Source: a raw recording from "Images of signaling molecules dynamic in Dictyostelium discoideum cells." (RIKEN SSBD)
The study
The authors film starved Dictyostelium amoebae by confocal microscopy (Olympus FV1000, 60x/1.35 oil) to compare where and when two chemotaxis signals, soluble guanylyl cyclase (sGC, which makes cGMP) and the lipid PIP3, appear at the cell membrane. Across the collection, cells migrate spontaneously or receive cAMP as a gradient, a uniform step or brief pulses.

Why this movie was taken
It is the recording that images sGC together with F-actin. One wild-type AX2 cell, starved 5-7 h, is on glass in 1 µM latrunculin A, a low dose of an actin polymerisation inhibitor. The time since drug addition is unknown and no cAMP stimulus is reported. Left, green: sGC-GFP (full-length sGC). Middle, magenta: mRFP-LimE-delta-coil (F-actin reporter). Right: merge, where overlap of similar brightness looks white. A single confocal plane at the bottom, glass-facing surface; events higher in the cell are not seen. 120 frames, 5 s apart, 0 to 595 s; 0.174 µm per pixel. Lightly smoothed, fixed contrast per channel (gamma 0.85), no bleach or drift correction. No untreated control is in this file.

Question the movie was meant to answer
How are sGC and F-actin distributed at the bottom surface over time, and how do the two patterns relate in space and time?

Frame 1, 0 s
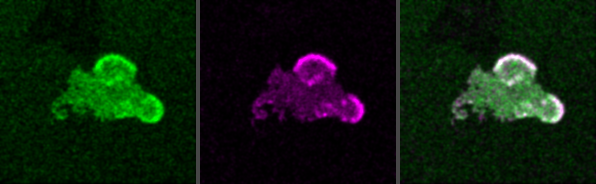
A starved Dictyostelium amoeba crawls by polymerising actin beneath the membrane at its front while myosin II contracts the rear and sides. Work in other cells shows that soluble guanylyl cyclase (sGC) makes the cGMP that promotes myosin II assembly, and that sGC protein can itself be recruited to the leading edge, partly through F-actin. This movie asks whether sGC and F-actin occupy the same membrane regions, and rise and fall together, with no reported cAMP to direct them. Latrunculin A sequesters actin monomers, but at this dose it probably weakens the network rather than abolishing it.

The cell still assembles cortical actin and has two competing fronts. LimE marks F-actin along the convex margins of two rounded lobes, and sGC is enriched along the same rims, though much sGC remains spread through the cell. F-actin also forms patches at the inner base of the larger lobe, nearly enclosing it, which could mean a wave-like actin domain. The opposite margin is ragged, with thin processes and little F-actin, probably a retracting or weakly adherent edge. The outermost rim is richer in LimE than sGC, but channel brightness and alignment could explain that. One frame cannot show direction, order or dependence.

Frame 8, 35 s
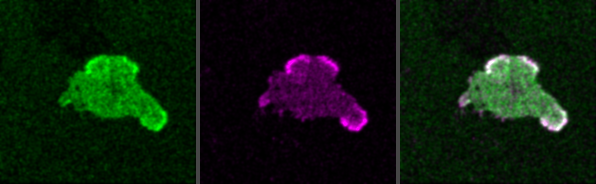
The cell keeps both fronts active but reshapes them. The smaller lobe pushes outward on a lengthening neck, with LimE and sGC staying at its advancing tip, so new F-actin is probably being assembled there despite latrunculin. The larger lobe barely advances; it widens sideways and flattens. From about 30 s its continuous actin rim opens at the centre, and by 35 s two arcs remain, with sGC showing a similar break. This resembles the front splitting seen in crawling Dictyostelium, perhaps because local inhibition or monomer shortage shuts off the middle.

The F-actin patches at the bases of both lobes fade within 10-20 s without clearly travelling inward, which weakens the wave-like reading. sGC loses its matching basal enrichment at the larger lobe over a similar period, with no clear lead or lag at 5 s sampling.

The ragged margin draws in, supporting retraction. Its tip retains LimE while sGC there is no brighter than in the cell body. The ratio of sGC to LimE is nevertheless about the same as on the lobe rims, so a thin process holding little cytosol could explain the low sGC without any separate rule for its recruitment.

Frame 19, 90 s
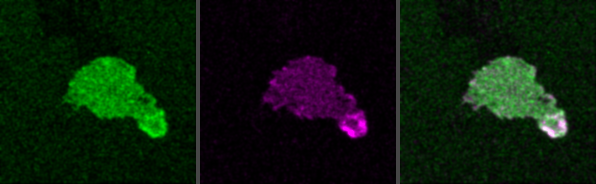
The cell resolves its competing fronts in favour of the smaller lobe. Of the two arcs left by the split, the one nearer the small lobe loses its F-actin by 45 s. The other survives and regains LimE along its inner side, forming a nearly closed ring by 55 s that breaks up and is gone by 80 s. Weaker sGC enrichment follows the same outline and fades over the same period, with no resolvable lead or lag. The small lobe stays bright, so bleaching cannot explain the loss.

This returning inner border revives the wave-like reading that I discounted at 35 s: F-actin and sGC may mark the edge of an excitable membrane domain. Competition for actin monomers or an inhibitor could explain the single survivor, but chance extinction would too.

The extinguished margin stays spread, so adhesion probably outlasts dense F-actin. The small lobe advances only slightly, while LimE extends around its base and sGC more faintly outlines its rim. LimE at the ragged margin's tip also fades.

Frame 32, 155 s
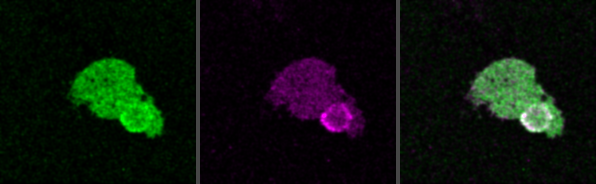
The F-actin domain leaves the lobe's tip and moves back toward the cell body, so the surviving front is not a stable leading edge, as my 90 s note implied. LimE forms a ring filling the lobe until about 110 s. By 120 s the ring has shifted inward, leaving a dimmer distal margin, and by 135 s it has widened into the neck. LimE returns briefly to the tip while the inner border breaks into patches at 145 s. By 155 s a rounder closed ring sits where lobe meets body, and the tip has lost its F-actin but remains spread.

Much of this ring now crosses the ventral membrane away from the free edge, strengthening the wave reading. Actin probably assembles at an advancing border and disassembles behind, though a cup touching the glass could look similar. Whether the final ring is the old one reformed or a new one is unclear.

sGC follows the ring to its new site with no clear lag. Inside this small ring sGC is only slightly above the body level, and LimE is slightly raised too, so there is no sign that sGC recruitment extends beyond the actin border.

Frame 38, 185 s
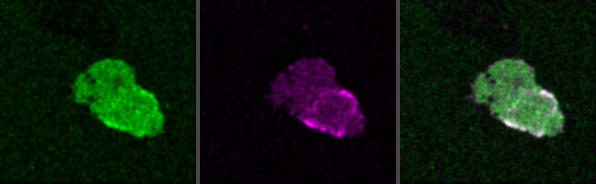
The F-actin ring at the junction of lobe and body expands and reshapes the cell. After little growth until about 160 s, its LimE border spreads sideways and toward the body, and the enclosed area more than doubles, from about 23 to 55 µm², by 180-185 s. Where it meets the free edges the membrane bulges out, filling the neck and its small gap, so actin there probably pushes. This favours a spreading wave over a closing cup, though a separate LimE patch at the neck margin at 165 s seems to merge with it.

The border barely invades the tip it recently left, perhaps because that membrane is still refractory. LimE is strongest along the free edges and fainter on the body-facing border.

sGC again tracks the rim without a clear lag. Inside the ring sGC and LimE are both about 15% above the body, so sGC is not selectively retained behind the actin border. The sGC background dips at about 155-160 s and recovers by 170 s while both labels look briefly brighter in the cell, so only contrasts within a frame are reliable. Small gaps open in the old ragged side by 185 s, suggesting local loss of substrate contact.

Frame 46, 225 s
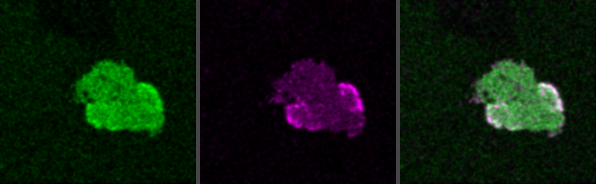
The cell splits its single F-actin wave into two, which become opposing fronts. By 200 s the body-facing border has broken up and LimE has concentrated in two arcs on opposite free edges. Each arc regains an inner border, so by 220 s two smaller rings enclose two bulging lobes, with little F-actin between them. The split recalls the one at 35 s, but here both fragments survive. Probably each excitable domain persists where it meets fresh membrane while inhibition or actin disassembly quenches the middle; a shared monomer pool could also limit them.

F-actin returns to the old tip at about 190-205 s, where a small protrusion forms, then weakens there. This fits membrane recovering from refractoriness, roughly 40 s after the earlier loss, but the recovered tip does not hold a front.

sGC divides with LimE, with no resolvable lag. Between the rings both labels stay modestly above the ragged region, by roughly 10-25%, so this does not show sGC outlasting F-actin; closer contact or more cytosol in the focal plane could raise both. Gaps in the ragged side enlarge and then partly close, suggesting reversible loss of contact.

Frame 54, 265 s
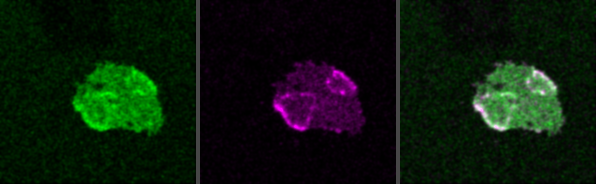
The two F-actin waves persist as separate fronts, and both travel toward the old ragged side, away from the recently used tip. The wave nearer the ragged edge roughly doubles its enclosed area by 265 s, its free edge pushing out to fill the adjacent notch. The other breaks at about 240 s: the part nearer the old tip loses LimE by 250 s, while the opposite end closes into a small ring that then grows along the margin and fills its own notch. This bias fits spread into membrane that has rested longest, with refractory membrane behind, though local adhesion or tension could also steer it.

LimE stays strongest on the outward-pushing edges and thinner on the body-facing borders, perhaps because the free edge combines protrusive actin with wave actin.

sGC follows both rings without a resolvable lag, including faintly on the inner border. Inside the rings sGC and LimE are each only 10-20% above the body level, so the enrichment of both belongs mainly to the borders. Small gaps persist in the ragged region, which still lacks strong F-actin.

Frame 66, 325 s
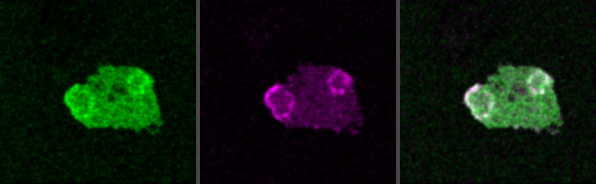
The cell keeps two separate F-actin domains, but they now behave differently. The one nearer the ragged edge collapses and rebuilds: its body-facing LimE border breaks up at about 275 s and is gone by 285 s, leaving an arc on the free edge. By 305 s that arc has regained an inner border, and after a partial split at 315 s it becomes a rounder ring by 325 s inside an outgrowing lobe. This repeats the arc-to-ring sequence of 55 and 220 s, so the free edge probably reseeds the wave.

The other domain rounds up by 275 s, then hardly grows and sits back from the margin by 300-305 s. LimE flares along the neighbouring free edge at 315-320 s, but the arc fades by 330 s without starting a new ring, so an edge arc does not always rebuild a domain. This stall weakens my claim of steady spread into rested membrane and leaves room for a cup-like structure.

sGC loses and regains the inner border with LimE, with no resolvable lag, suggesting tight coupling without proving actin dependence. Between the domains, a diffuse patch about 3.5 µm across loses sGC but almost no LimE. It is probably the nucleus, which would exclude a large enzyme; smaller spots dim in both labels are more likely vacuoles or local lift-off.

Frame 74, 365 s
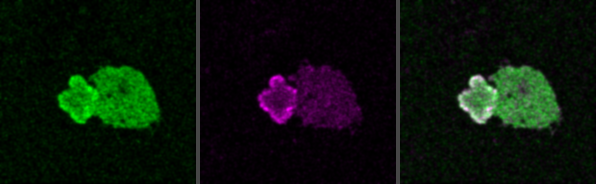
The cell again ends up with one dense F-actin front. The stalled domain shrinks from about 330 s: its LimE ring breaks, closes to a smaller ring set back from the free edge by 340 s, becomes a faint spot at 350 s and is gone by 360 s. Inward closure strengthens the cup alternative, although a collapsing wave would look similar. The margin there stays spread.

The rebuilt domain survives with a complete LimE border. Its body-facing side barely advances, while the cell margins beside it draw in, leaving a briefly visible thin process and a constricted junction. Local contraction or detachment probably causes this, though myosin is not imaged. LimE concentrates at the lobe's corners by 345-350 s, and these then bulge into smaller lobes, so protrusion seems to break up into local sites.

sGC shrinks and disappears with the failing ring and outlines the surviving lobe, including its body-facing border, more clearly than before. No lag is resolvable, so co-recruitment is supported but causation is not.

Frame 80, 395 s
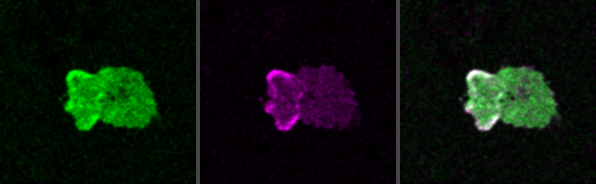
The cell's surviving F-actin domain first consolidates, then starts to split for a third time. By 375 s the corner lobes have merged into one smooth, closed LimE ring, so my 365 s idea that protrusion was breaking up into local sites was premature. The ring then lengthens crosswise and its two ends push outward, widening the junction with the body. From about 385 s LimE concentrates at these ends while the distal margin thins, and by 395 s the body-facing border has broken into spots. Two arcs on opposite free edges remain, plus a small patch at the distal margin, which draws in apart from a short point.

This repeats the pattern at 200 s and fits an excitable domain failing in its middle, through inhibition or actin disassembly; whether both arcs survive is still open. The body-facing border advances little before it breaks up, so here growth is mostly along the free edges.

sGC redistributes to the same arcs and dims along the broken inner border, without a resolvable lag. Inside the domain it stays close to the body level.

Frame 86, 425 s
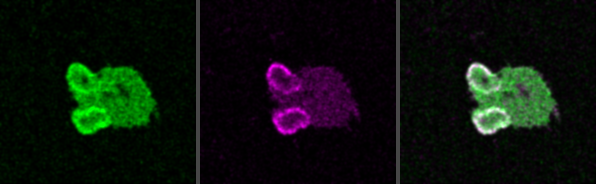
The cell completes its third split, and both actin arcs survive as separate fronts. At 400 s LimE briefly outlines two adjoining compartments, but these inner outlines weaken by 405 s, so this first partition does not hold. From about 410 s each free-edge arc gains a new inner border; the ring on the flank away from the earlier collapsed domain closes by about 415 s, and the other is nearly closed by 425 s. Part of the old body-facing border persists near this second arc until about 410 s.

The margin between the arcs loses LimE, leaves a thin process at 415-420 s and draws back into a notch by 425 s, while both lobes bulge outward. Loss of protrusive actin there probably lets tension or contraction retract it.

sGC outlines the new inner borders alongside LimE, with no resolvable lag. Its enrichment is now clearest on the rims, with darker interiors, so nothing suggests lasting recruitment behind dense actin. A small void in one lobe could be a vacuole or local lift-off.

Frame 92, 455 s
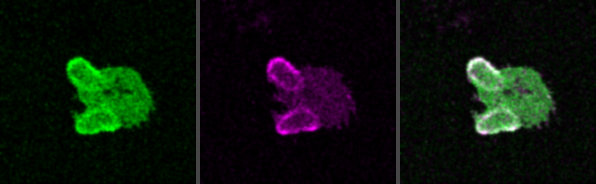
The cell keeps both fronts from its third split alive, but their actin domains extend differently. The domain that closed later pushes its LimE-rich tip outward, lengthening its lobe. Its body-facing border weakens and opens at about 435-445 s, then is faintly re-outlined by 455 s, so protrusion at the tip continues without a complete ring. The other domain lengthens mainly along the free margin toward the body, while its outer end draws back slightly. This fits an actin wave spreading into adjoining membrane more than a closing cup, though passive reshaping could contribute.

The LimE-poor margin between them retracts into a deeper notch, leaving thin processes. Fine LimE-bearing projections also appear along the margin opposite the lobes; they are probably retraction fibres. They look poor in sGC, but they hold little cytosol, so this does not show that F-actin there fails to concentrate sGC.

sGC follows both rims without a resolvable lag, but marks the body-facing borders less sharply than LimE. The small void in one lobe is gone by 430 s, consistent with brief lift-off or a moving vacuole.

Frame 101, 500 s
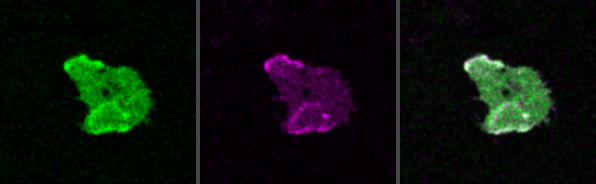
The cell keeps both actin domains, but they now diverge: one retreats to a free-edge arc while the other spreads into the body's ventral membrane. In the lengthened lobe, LimE rebuilds a nearly closed ring by 470-480 s. Its body-facing border then fades, and by 500 s LimE remains only along an irregular outer edge, with no net advance. The other domain weakens on its body-facing side at about 470 s, regains that border by 480 s and bows it well into the body by 500 s. LimE meanwhile thins on its free edge, and its old outer end draws back, leaving thin processes. This inward spread favours a wave over a closing cup, perhaps entering membrane that has recovered excitability.

sGC follows both changes without a resolvable lag. Its beaded body-facing border at 480 s is at least as clear as LimE's, so the weaker marking I noted at 455 s was temporary. A rounded void persists mid-body in both channels, probably a vacuole or local lift-off.

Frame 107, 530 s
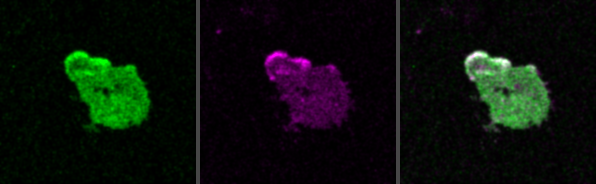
The cell returns to one dominant F-actin domain, but the outcome reverses what 500 s suggested: the spreading domain dies and the arc rebuilds. The body domain stops advancing. Its LimE border is still traceable at 510 s, breaks up at 515-520 s and is gone by 525 s. It fades largely in place rather than closing to a point, which fits a collapsing wave better than a sealing cup. The margin there then draws in, leaving thin processes, probably because protrusive support is lost.

In the other lobe, LimE spots appear on the body-facing side at 510 s and join into a nearly closed ring by 525-530 s as the lobe rounds outward. This again suggests that a free-edge arc can reseed a domain; freed actin monomers could help. A small LimE patch with sGC also appears on the neighbouring body shoulder.

sGC enters the new border with LimE. On the dying border it becomes patchy but stays raised where LimE is brightest until about 515 s, then both fall together by 525 s, so sGC shows no clear lead in the loss either.

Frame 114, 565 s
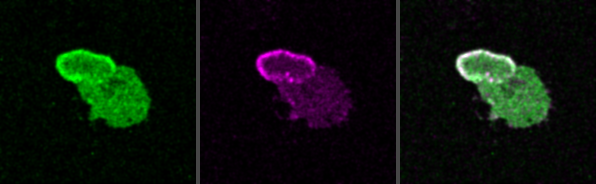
The cell consolidates its surviving actin domain into one broad front. The rebuilt ring and the adjoining LimE-rich bulge share one outline: the notch between them fills by about 550 s, and by 565 s a smooth closed border encloses about twice the 530 s area, in a lobe roughly a quarter longer crosswise. Growth is not only at the margin. The free edges push outward, and at about 550-560 s the body-facing border shifts 1-1.5 µm into the body, as expected of an actin wave entering new ventral membrane. A similar crosswise lengthening preceded the third split, but this front has not split.

The LimE patch on the body shoulder fades by 540 s and the shoulder flattens, so the new patch noted at 530 s did not become a front.

sGC strengthens along the free rim with LimE, without a resolvable lag. On the body-facing side, LimE breaks into bright spots by 555-565 s, whereas sGC is a diffuse band that blurs in the middle, so the two are not strictly matched there. The LimE-bearing stub on the retracting side, by contrast, carries about as much sGC relative to LimE as the rim. The small mid-body void shrinks away, consistent with a moving vacuole or renewed contact.

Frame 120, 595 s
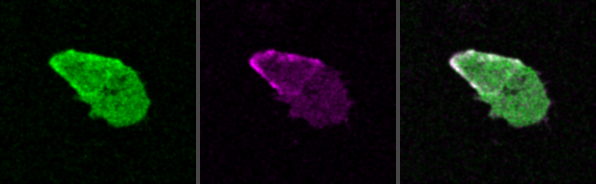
The cell's surviving actin domain keeps spreading into the body rather than splitting. LimE on both free edges extends bodyward and smooths the notch at the shoulder by about 580 s, turning the rounded lobe into a wedge with a narrowing tip that advances about 1 µm. The body-facing border is patchy at 565-570 s and faint at 575-590 s, yet moves another 1-2 µm bodyward. By 595 s a thin, nearly straight LimE line crosses the ventral surface well inside the body. This fits an advancing actin wave that pulls its flanks along with it better than a closing cup.

sGC outlines the new inner border faintly, with no resolvable lag. At the tip sGC dims from about 585 s while LimE there falls little; along the flanks sGC holds steady. The two are therefore not in fixed proportion at an ageing front. Two mid-body patches remain beside the border: one dim in both labels, probably a vacuole or lift-off, and one poor in sGC but not in LimE, probably the nucleus.

Overall, sGC and dense F-actin repeatedly share domains despite latrunculin and no reported cAMP; this supports close coupling, but not which recruits which.

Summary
The starved cell assembles F-actin under latrunculin in transient domains on its ventral membrane. LimE outlines arcs and rings; where these meet the free edge the membrane usually bulges out, and margins losing LimE may stay spread or retract. Two lobes compete at 0 s. The larger one's front splits at 30-35 s and dies by 80 s. The smaller one's domain leaves its tip, moves toward the body by 155 s and more than doubles in area until 185 s. It splits at about 200 s; both daughters form rings by 220 s and move toward the old ragged side. One closes and vanishes by 360 s. The survivor splits again at 395-425 s, one daughter collapses by 525 s, and the other spreads into the body from about 550 s to 595 s.

This fits excitable actin waves with local refractoriness. In other Dictyostelium cells such waves form at the border of PIP3-rich membrane [PMC2851664], and macropinocytic cups are interpreted as stalled waves [PMC7616836], so wave and cup need not be exclusive readings. Other work links cGMP to myosin II, and sGC's N-terminal region to cortical F-actin [PMC11988041]; cGMP and myosin II were not imaged here.

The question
The movie answers this partly. Its spatial answer is fairly clear: sGC is enriched on the same free-edge arcs and ring borders as dense F-actin (0, 365, 455 s), above a substantial sGC signal throughout the cell. The two form, split and disappear together (200-220, 325-360, 395-425, 515-525 s); their correlation along the cell rim peaks at zero delay, so any lag is below the 5 s sampling. sGC enrichment is modest, about 1.4-1.6 times the body against two to three times or more for LimE. Inside rings both labels are usually within 20% of the body, so sGC shows no selective persistence behind the actin border. The match is imperfect: LimE spots on the body-facing border at 565 s lack crisp sGC, and sGC dims at the tip from 585 s while LimE stays. One cell, one plane and no untreated control or actin-free condition leave causation and latrunculin's effect unresolved.

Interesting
1. Actin domains split three times (about 35, 200 and 395 s), and arcs left on free edges often rebuilt rings, though not beside the stalled domain at 315-330 s. Edge membrane may reseed waves while inhibition quenches the middle. The sequence is clear; the mechanism is uncertain. Test: image active Ras and PIP3 with LimE in many cells, varying latrunculin dose.

2. sGC is nearly as enriched on body-facing borders (about 1.4-fold) as on free edges (about 1.5-fold), whereas LimE falls from about three-fold to two-fold. sGC may follow a membrane signal at the domain border more than the amount of F-actin. Confidence is low, since cytosolic sGC and blurred cell edges distort these ratios; they also explain why thin processes look poor in sGC. Test: add a membrane and a volume marker, and compare sGC mutants and Ras or PI3K inhibition.

3. The initially ragged side became the dominant front by 365 s, without reported cAMP. Refractory membrane behind the waves may redirect polarity. The reversal is clear; its cause is a guess, as adhesion or tension could steer it. Test: trigger Ras optogenetically at recently used and rested sites, while imaging myosin II and substrate contact.

